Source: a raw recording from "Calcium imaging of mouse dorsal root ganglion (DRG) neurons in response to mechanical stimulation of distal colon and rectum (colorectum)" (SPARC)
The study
The authors keep mouse colorectum, spinal nerves and DRGs connected ex vivo, stimulate the colorectum mechanically and then chemically, and image the ganglia to find which neurons respond and where they lie.

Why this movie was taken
It is one of many recordings made across ganglia, mice and stimuli, not chosen for its content. It shows the T13 DRG of a male mouse (20.1 weeks, saline group). VGLUT2 sensory neurons express GCaMP6f (brighter when calcium rises); only a small share of a ganglion's neurons serve the colon. The stimulus, inferred from the file name, is probably graded distension (15 to 60 mmHg); onset times are not recorded. 'lyr2' may mean a second focal layer. Top: widefield fluorescence, reduced in size. Bottom: the same field aligned, showing each spot's rise over baseline relative to its surroundings (black none, white 5%), lightly smoothed; whole-field changes are hidden, and movement, focus shifts, debris or dust can also light it up. 177 frames, 0 to 29.9 s, one kept in 17, so brief events can be missed. Scale not recorded.

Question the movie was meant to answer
Do any neurons in this ganglion change their calcium signal during the recording, and if so, where and when?

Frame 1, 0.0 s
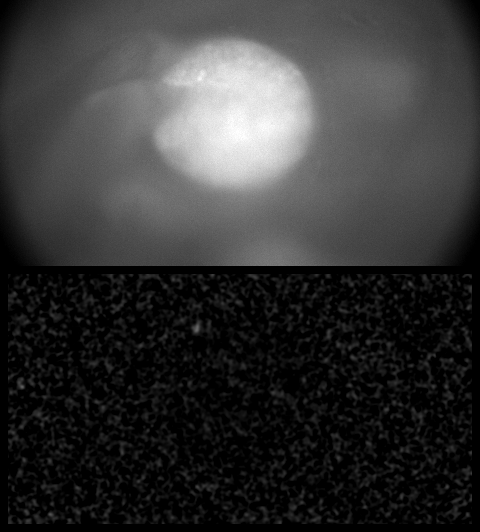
The T13 ganglion houses the cell bodies of sensory neurons whose axons run out to the body wall and viscera and centrally into the spinal cord. A small share of them normally serve the colorectum. Stretch of the gut wall opens mechanosensitive channels in their endings, and the resulting spikes travel up the axon. When spikes reach the soma, voltage-gated calcium channels let calcium in, and GCaMP6f brightens within a fraction of a second, then fades as calcium is pumped out or buffered. The experiment asks which somata do this when the colon is probably distended; T13 lies toward the upper end of the colon's spinal supply, so responders may be few.

The ganglion now appears largely at rest. Its packed VGLUT2 neurons give a bright resting glow, with individual somata resolved mainly along one margin and the rest blurred by out-of-focus cells. One or two somata beside the notch in the ganglion's edge stand out from their neighbours. The one weak rise over baseline belongs to neither: it lies one to two soma widths away, toward the outer margin, in a cell that is inconspicuous at rest. That could be ongoing firing or calcium decaying from earlier activity, and a single frame cannot decide. No other neuron rises convincingly above noise.

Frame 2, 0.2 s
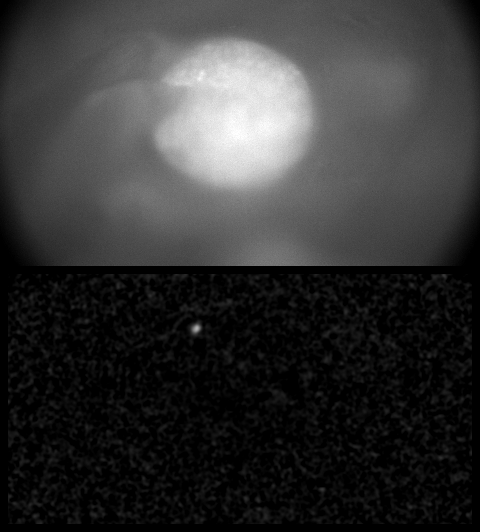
One neuron near the notch has probably just fired, because calcium in its soma climbs within about 0.2 s. The weak, ragged rise seen there before is now a compact, rounded spot well above the noise, peaking at roughly 3% over baseline. Spikes open voltage-gated calcium channels in the soma almost at once, and GCaMP6f is known to follow on this timescale. The rise makes calcium simply decaying from earlier activity less likely.

A faint arc along the nearby ganglion margin suggests slight tissue movement. However, the active soma is a neighbour of the conspicuous bright ones and not one of them, and neither they nor the other resolved somata of that margin light up with it, which favours calcium entry in one cell over a shifted bright object. The rest of the ganglion stays quiet. Whether colonic stretch drove this neuron, or it fires spontaneously, remains open.

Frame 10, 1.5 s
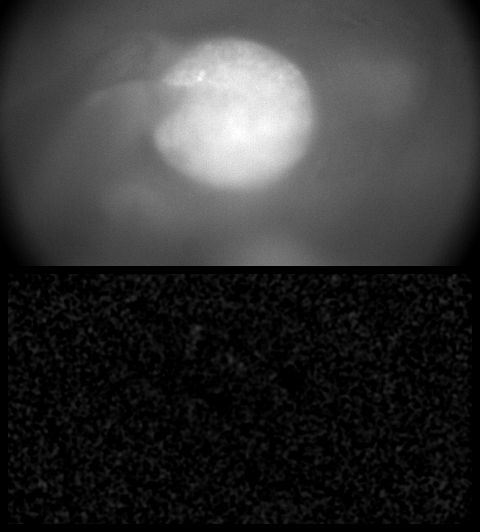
The neuron near the notch is clearing the calcium it took in. Its signal peaks at about 0.3 s, fades steadily through 0.7 to 1.0 s, and by 1.4 to 1.5 s is barely above the noise. This fast rise and roughly one-second fall is the shape expected of GCaMP6f after a single spike or a short burst: calcium channels close within milliseconds, then buffers, the plasma-membrane pump and uptake into stores lower calcium while the indicator releases it. Continued firing would probably have held the signal up, so the cell has apparently fallen silent or nearly so.

The spot shrinks in strength without moving, and the margin arc does not persist alongside it, which weakens the tissue-shift explanation, though a brief shift and return is not excluded. No other neuron rises convincingly. A brief event in one cell looks more like sparse or spontaneous firing than a sustained response to held distension, but without an onset time this is a guess.

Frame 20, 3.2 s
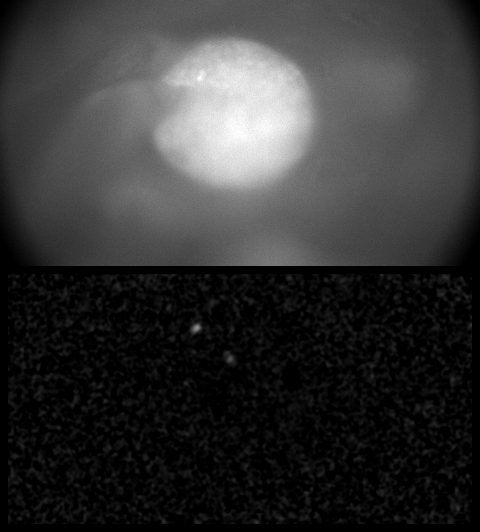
The neuron near the notch has probably fired again. Its calcium stays near baseline from 1.9 to 2.7 s, then by 3.2 s climbs to a compact spot in the same place, about 3 s after its first peak. A second rise without the margin arc makes tissue shift less likely and suggests intermittent firing: brief calcium entry, clearance, then another spike or burst.

A second candidate lies deeper, just beyond the notch's inner end. The faint signal there at 1.5 s, which I passed over as noise, now looks like its start; it strengthens by about 2 s and remains at 3.2 s. Holding that long suggests repeated low-rate spikes keeping pace with calcium removal, though slow focus drift could contribute. Its two-lobed shape may mean two neighbouring somata. A third weak spot at 1.9–2.0 s fades too quickly to call. The different timing of the two main sites argues for separate inputs or spontaneous firing; neither can be tied to distension.

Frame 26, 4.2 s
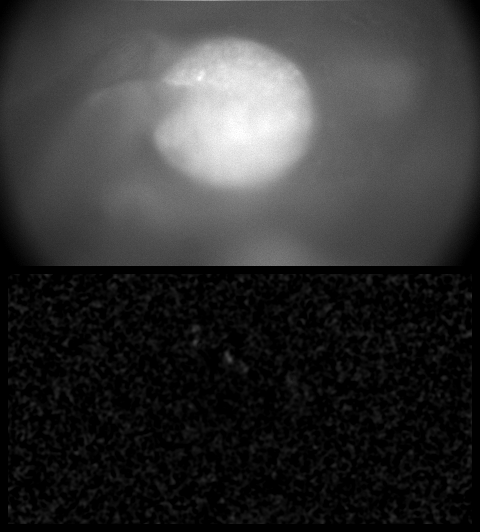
The neuron near the notch is clearing its second calcium load much as it did the first. Its soma stays bright to about 3.4 s, fades through 3.6 to 3.9 s and is close to noise by 4.2 s. Two similar falls of roughly a second, in the same place, fit separate spikes or short bursts with silence between them, each followed by buffering and pumping out of calcium.

As it fades, a weak spot emerges beside it from about 3.9 s and holds to 4.2 s. This may be a neighbouring soma beginning to fire, but it is faint enough to be a residue of slight tissue movement.

The deeper site keeps its signal but becomes a slanted streak, with a faint extension further into the ganglion at 4.2 s. Low-rate firing in adjacent somata could do this; so could a shifting tissue edge or focus, so I trust this site less than the notch neuron. No widespread recruitment suggests a strong distension response.

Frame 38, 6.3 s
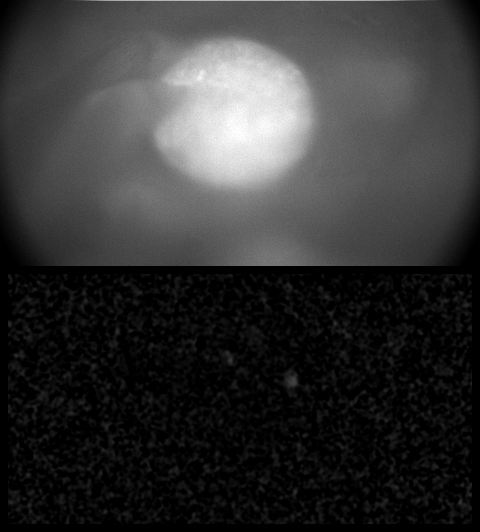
A third neuron has probably joined in, on the far side of the ganglion from the notch and just inside the opposite margin. Its calcium is barely above noise at 4.2 s, climbs to a compact, soma-like spot by 4.9 s, holds to 5.3 s, and is lost in noise by 5.9 s. By 6.3 s the same spot is back, so calcium has entered again. A slower climb than the notch neuron's first rise could mean a few spikes adding up, with a pause long enough for pumps and buffers to clear the load before the next spike or burst. The adjacent margin does not light up, which favours a cell over tissue movement, though a brief focus shift is possible.

The weak signal around the notch fades without a clear third rise, leaving the suspected neighbour unsupported. The deeper site persists but dims, giving no new sign of firing. Activity remains sparse and unsynchronised, so distension is still unproven as its cause.

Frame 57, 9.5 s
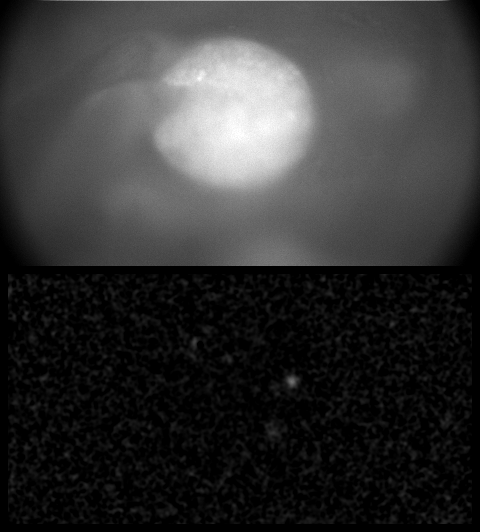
The third neuron, inside the margin opposite the notch, has probably switched from a brief event to sustained firing. Its calcium climbs further by 6.8 s and then holds as a compact spot through 9.5 s, although the notch neuron cleared each load in about a second. If this cell's pumps and buffers work at a similar pace, spikes must keep arriving to replace the calcium they remove. A slowly adapting stretch-sensitive afferent could behave this way during held distension, but so could a spontaneously active cell. The steady position and quiet margin make tissue shift less likely.

A neighbouring soma, about one and a half soma widths from it toward the margin, may have fired once: its calcium rises within about 0.4 s to a peak at 7.3 s and is gone by 8 s, much the shape of the notch neuron's transients, though fainter.

A fourth candidate appears by 7.8 s, near the margin opposite the resolved somata, and persists faintly. Its broad, blurred outline fits a soma below focus, though focus drift is possible.

The deeper site fades further. The weak signal beside the notch at 9.5 s lies on the bright body, which had dimmed and shifted and is now recovering, so it is more likely movement or focus than a third firing.

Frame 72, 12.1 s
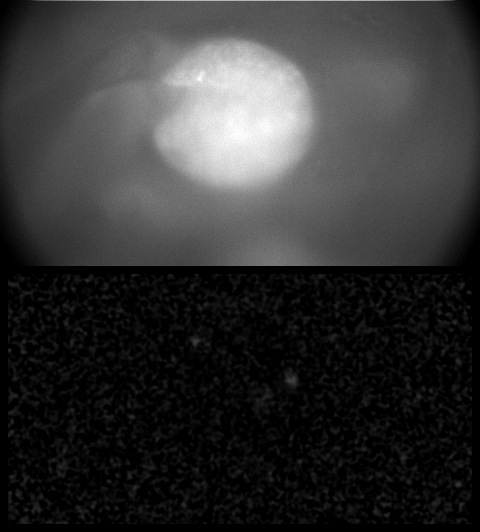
The third neuron, inside the margin opposite the notch, is probably still firing but beginning to slow. Its calcium holds through 10.9 s, then eases down, and by 12.1 s the spot is clearly dimmer and more diffuse, though still above noise. A cell that stopped outright would probably clear its load in about a second, as the notch neuron did, so a gentle decline after some five seconds of elevation fits spikes arriving less often. Spike-frequency adaptation in a stretch-sensitive afferent could do this, as could waning spontaneous activity or a slow loss of focus.

Its neighbour toward the margin has probably fired a second time. Calcium there jumps between 9.9 and 10.2 s and falls by half in about 0.5 s, at the same place and with much the same shape as at 7.3 s. A repeat like this argues for a separate cell giving isolated spikes or short bursts.

The fourth candidate fades from 9.9 s and is lost by about 11.2 s; its rise and fall were slow and shallow, so it remains doubtful. A broad, faint patch deeper than the third neuron at 12.1 s is too new to call.

Beside the notch, a weak signal persists on the flank of the bright body. It lacks the fast rise and fall of the notch neuron and does not share its position, so small displacement of that body explains it better than firing.

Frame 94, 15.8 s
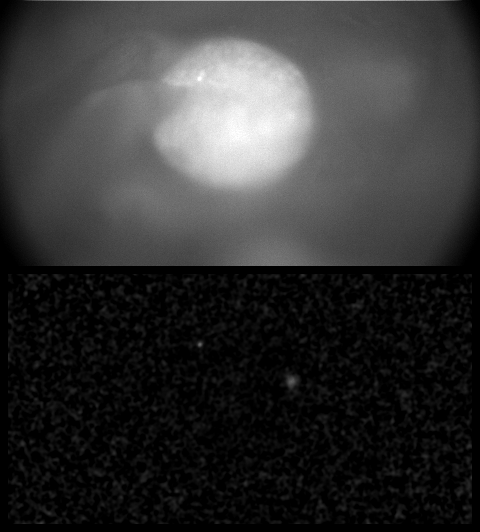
Two neurons change in this interval. The notch neuron probably fires a third time, some nine seconds after its second event: its calcium climbs from 12.4 s, peaks at 12.7 to 12.9 s and clears by about 13.6 s, in the same soma and with the same quick rise and roughly one-second fall, but at about half the height of the first. So long a silence followed by one more spike or short burst fits intermittent, low-rate firing.

The third neuron, inside the margin opposite the notch, probably pauses and then fires again. Its calcium rebounds slightly at 12.7 s, weakens by 13.3 s, is lost in noise at 13.9 s, and returns at the same place by 14.6 s, strengthening by 15.8 s. Clearance within a second followed by renewed entry fits bursts separated by a silence, much like its gap at 5.9 s. The steady slowing I proposed at 12.1 s therefore now looks wrong. The ganglion holds its position through the pause and the bright body does not dim, so a tissue or focus shift is an unlikely cause.

The broad patch deeper than this neuron fades over the same interval and may be a soma below focus. The pinpoint left beside the notch sits exactly on the conspicuous bright body and is far smaller than a soma's spot, so sharper focus there explains it better than firing. Activity remains sparse, and any distension response unproven.

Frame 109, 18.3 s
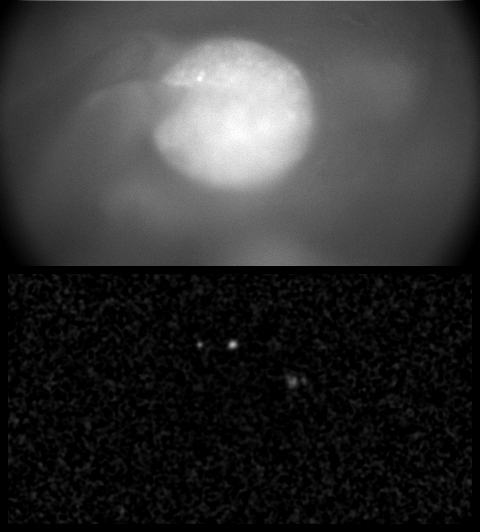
A neuron deeper in the ganglion, beyond the notch's inner end, has probably begun firing. Its calcium first rises above noise at about 17.0 s, stays modest through 18.0 s, then jumps by 18.3 s into a compact, soma-like spot, now the strongest signal in the ganglion. A low plateau followed by a jump within about 0.3 s fits a few spikes and then a faster burst, with calcium entering faster than pumps and buffers remove it. It lies about one and a half soma widths from the earlier deeper site, which is now near baseline, so this is a different source and the doubtful early signal did not come from this cell. The pinpoint on the bright body stays steady meanwhile, which argues against a focus shift.

The third neuron stays elevated, with a slight dip at 17.5–18.0 s, so its firing probably continues. Its neighbour toward the margin lights up again at 18.3 s, at the place where brief transients appeared at 7.3 and 10.2 s, so it has probably fired once more. The staggered onsets still suggest largely independent activity, and distension remains unproven.

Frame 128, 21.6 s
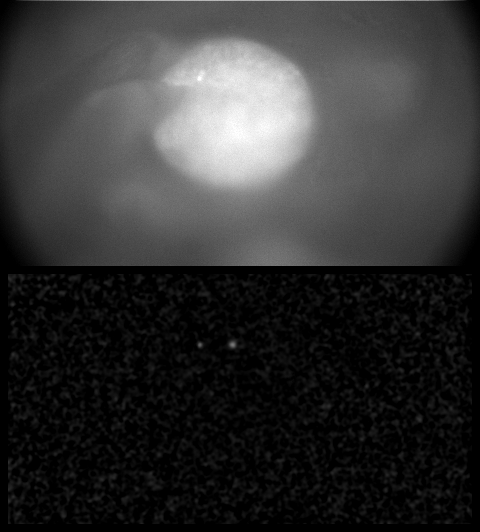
The third neuron, inside the margin opposite the notch, has probably stopped firing, while the deeper neuron beyond the notch's inner end keeps going for longer. The third neuron's calcium holds at 18.9 s, dims by 19.4 s and is lost in noise by 20.0 s, a fall of about a second that fits pumps and buffers clearing the soma once spikes cease. A faint trace at 21.1 s does not last, so it is too weak to call a new spike. The neighbour beside it peaks at 18.5 s and has mostly faded by 19.4 s; this third brief transient at one place, each clearing in about a second, supports a second active soma there that fires only now and then.

The deeper neuron stays elevated, peaks again at about 20.6 s, then dims by 21.1 to 21.6 s without reaching baseline. Repeated spikes probably held its calcium up before slowing or stopping. Its peak comes after the third neuron has gone quiet, so a focus shift common to both is unlikely, and separate drive or spontaneous firing fits better than a shared response to distension.

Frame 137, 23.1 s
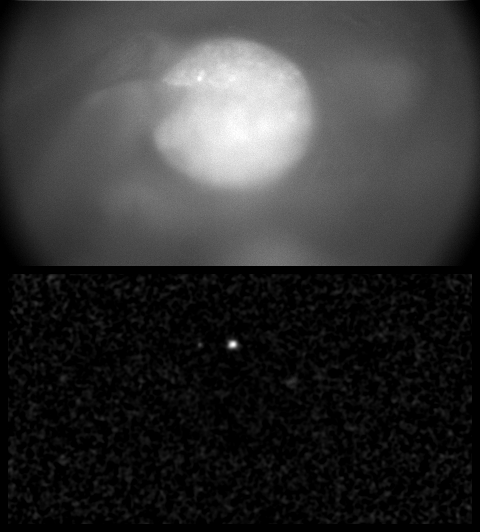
The deeper neuron beyond the notch's inner end is firing again, more strongly than at any time so far. Its calcium turns upward almost at once after the dip at 21.6 s, climbs through 22.4 to 22.8 s, and by 23.1 s reaches the top of the 5% scale, with a matching soma now faintly visible against the ganglion's resting glow. A stepwise climb over about 1.5 s fits spikes arriving faster than pumps and buffers can clear each load, so the earlier dimming was a slowing rather than an end.

The third neuron, inside the opposite margin, may be restarting: a weak, broad patch appears at or close to its site by 22.6 s and persists. If so, my note that it had stopped should read paused, for about 2.5 s.

The pinpoint beside the notch dims at 23.1 s, so a slight focus change may add to that last step, but the deeper neuron's rise began while the pinpoint was steady. The near overlap of two cells could reflect shared drive or chance.

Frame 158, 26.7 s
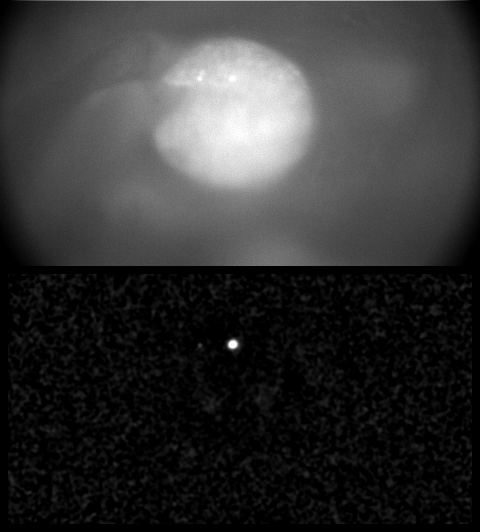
The deeper neuron beyond the notch's inner end has moved from intermittent bursts to sustained, probably faster firing. Its calcium goes past the 5% ceiling by 23.8 s and stays there to 26.7 s, and its soma now stands out plainly against the resting glow. Since the notch neuron cleared its loads in about a second, holding this level for some three seconds suggests spikes keep calcium entry matched to, or ahead of, removal; slower clearance of a large load could contribute. The clipped scale hides any further rise or modulation. The soma keeps its position and the pinpoint stays faint and steady, so a focus shift is unlikely to explain this.

The third neuron falls silent instead: its weak signal fades by 24.3 s and its site later drops below baseline, perhaps because the baseline included some of its earlier firing. Faint broad patches at 26.7 s are too weak to call. Stronger drive reaching one ending is possible, but without recruitment of others, distension remains unproven.

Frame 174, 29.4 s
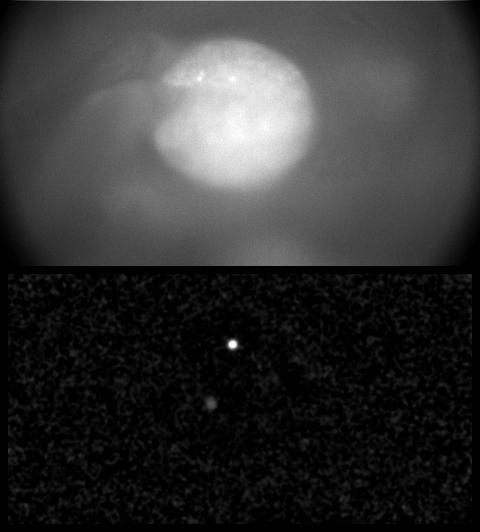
Another neuron, in the lobe across the notch from the resolved somata, has probably begun firing. One of the faint patches I left uncalled at 26.7 s now looks like its start: it stays near noise to 28.0 s, then gathers into a rounded spot by 28.5 s and strengthens through 29.4 s. So gradual a climb fits low-rate spikes whose calcium loads add up faster than pumps clear them. Its soft outline suggests a soma below focus, and the fading of the pinpoint beside the notch means slight focus drift could contribute.

The deeper neuron is still above the 5% ceiling, so its firing probably continues. However, its clipped core has shrunk and its soma stands out less from the resting glow than at 26.7 s, so calcium is probably easing as spikes slow. The third neuron stays silent. As the recording nears its end, the active cells remain few and staggered, which shows real but sparse activity without tying it to distension.

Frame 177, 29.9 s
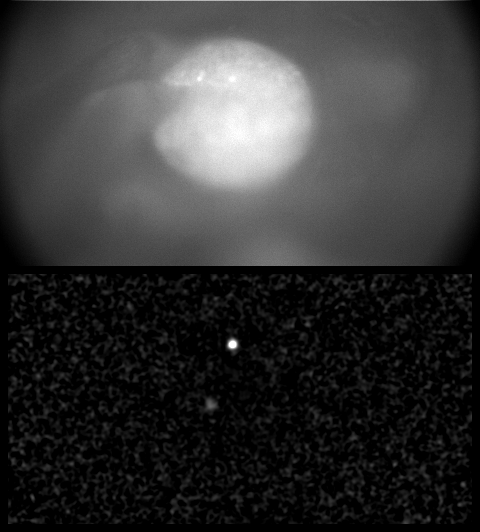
The deeper neuron beyond the notch's inner end and the newer one in the lobe across the notch both end the recording with raised and, if anything, still rising calcium. The deeper cell stays above the 5% ceiling and its clipped core widens again, so the easing seen by 29.4 s was a dip and not a continuing decline; spikes probably match or again outpace removal by pumps and buffers. The lobe neuron edges further up to its highest level yet, which fits low-rate firing whose calcium loads are still adding up. It does so as the notch pinpoint sinks into the noise, so slight defocus remains possible.

So several neurons do change their calcium: the notch neuron briefly, three times, twice in the first 4 s and once near 12.7 s; the third neuron intermittently from about 4.9 to 19 s, with a weak return at 22 to 24 s; its neighbour toward the margin briefly, near 7.3, 10.2 and 18.5 s; the deeper one from about 17 s, most strongly after 23 s; and, less securely, the lobe neuron from 28.5 s. Their staggered timing could reflect different thresholds and adaptation or spontaneous firing; without stimulus onsets, neither can be chosen.

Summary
The T13 ganglion holds the cell bodies of VGLUT2 sensory neurons. When spikes from their peripheral endings reach a soma, they open voltage-gated calcium channels; pumps and buffers then clear the calcium, so GCaMP6f tracks recent firing. Most of the ganglion stayed at its resting glow for the whole 30 s, while a few somata changed at staggered times.

A neuron near the notch probably fired briefly three times, peaking near 0.3 s, 3.2 to 3.4 s and, more weakly, 12.7 to 12.9 s, and clearing most of each load in about a second. A third neuron, inside the opposite margin, rose at about 4.9 s, then from 6.3 s stayed raised with a pause near 13.9 s, falling silent by 20.0 s except for a faint trace near 21 s and a weak return at 22 to 24 s. Its neighbour toward the margin gave three faint, brief transients, near 7.3, 10.2 and 18.5 s. A neuron deeper than the notch began at about 17.0 s, passed the 5% ceiling by 23.8 s and was still there at 29.9 s, suggesting sustained firing. A neuron in the lobe across the notch probably rose from 28.5 s and was still climbing at the end.

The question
Yes, some neurons change their calcium, but the movie answers only partly. The deeper neuron is clear: 23.1 s shows a compact soma in the rise map and faintly in the raw image, and 29.9 s shows it plainly in both, after reaching roughly 9% above its surroundings. The notch neuron is nearly as secure (0.3, 3.2 and 12.7 s): three transients of one shape in one soma, separate from the bright body beside it, whose own weak signals are better explained by movement or focus. The third neuron is probable, seen at 12.1 s as a soft spot that returned to one place. Its neighbour is probable but faint. The lobe neuron (29.9 s) is possible, since slight focus drift coincided. Without stimulus onsets or evidence of colonic projection, none can be called a distension response.

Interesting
First, the notch neuron's and the third neuron's neighbour's events were brief while the third and deeper neurons held calcium for seconds. In a similar mouse preparation, the signal from one spike returns to baseline within 1 to 2 s and repeated spikes summate (PMC6513768), so the brief events fit single spikes or short bursts and the held ones repeated firing. They could be rapidly and slowly adapting afferents, or cells that clear calcium at different speeds. I am fairly sure of the contrast, unsure of the cause. Identical electrical spike trains applied to the nerve would separate firing from clearance.

Second, the deeper neuron climbed strongly while the third was mostly quiet, and neither showed comparable activity in the mucosal shear recording of the same layer. This could be chance, different stretch thresholds, or interaction through satellite glia, whose gap junctions help raise neuronal excitability in mouse ganglia after colonic inflammation (PMC4602093), though this mouse was in the saline group. Confidence is low; repeated trials with logged pressure, then gap-junction block, would test it.

Third, the early signal near the notch's inner end (clearest at 2 to 4 s) lies about one and a half soma widths from the deeper neuron, so it is a different source. It may be a neighbouring active cell, hinting at clustered activity, or a moving tissue edge; its slow fade over the rest of the recording suits either. Confidence is low to moderate; confocal imaging with retrograde colonic tracer would tell whether two colonic neurons lie there.

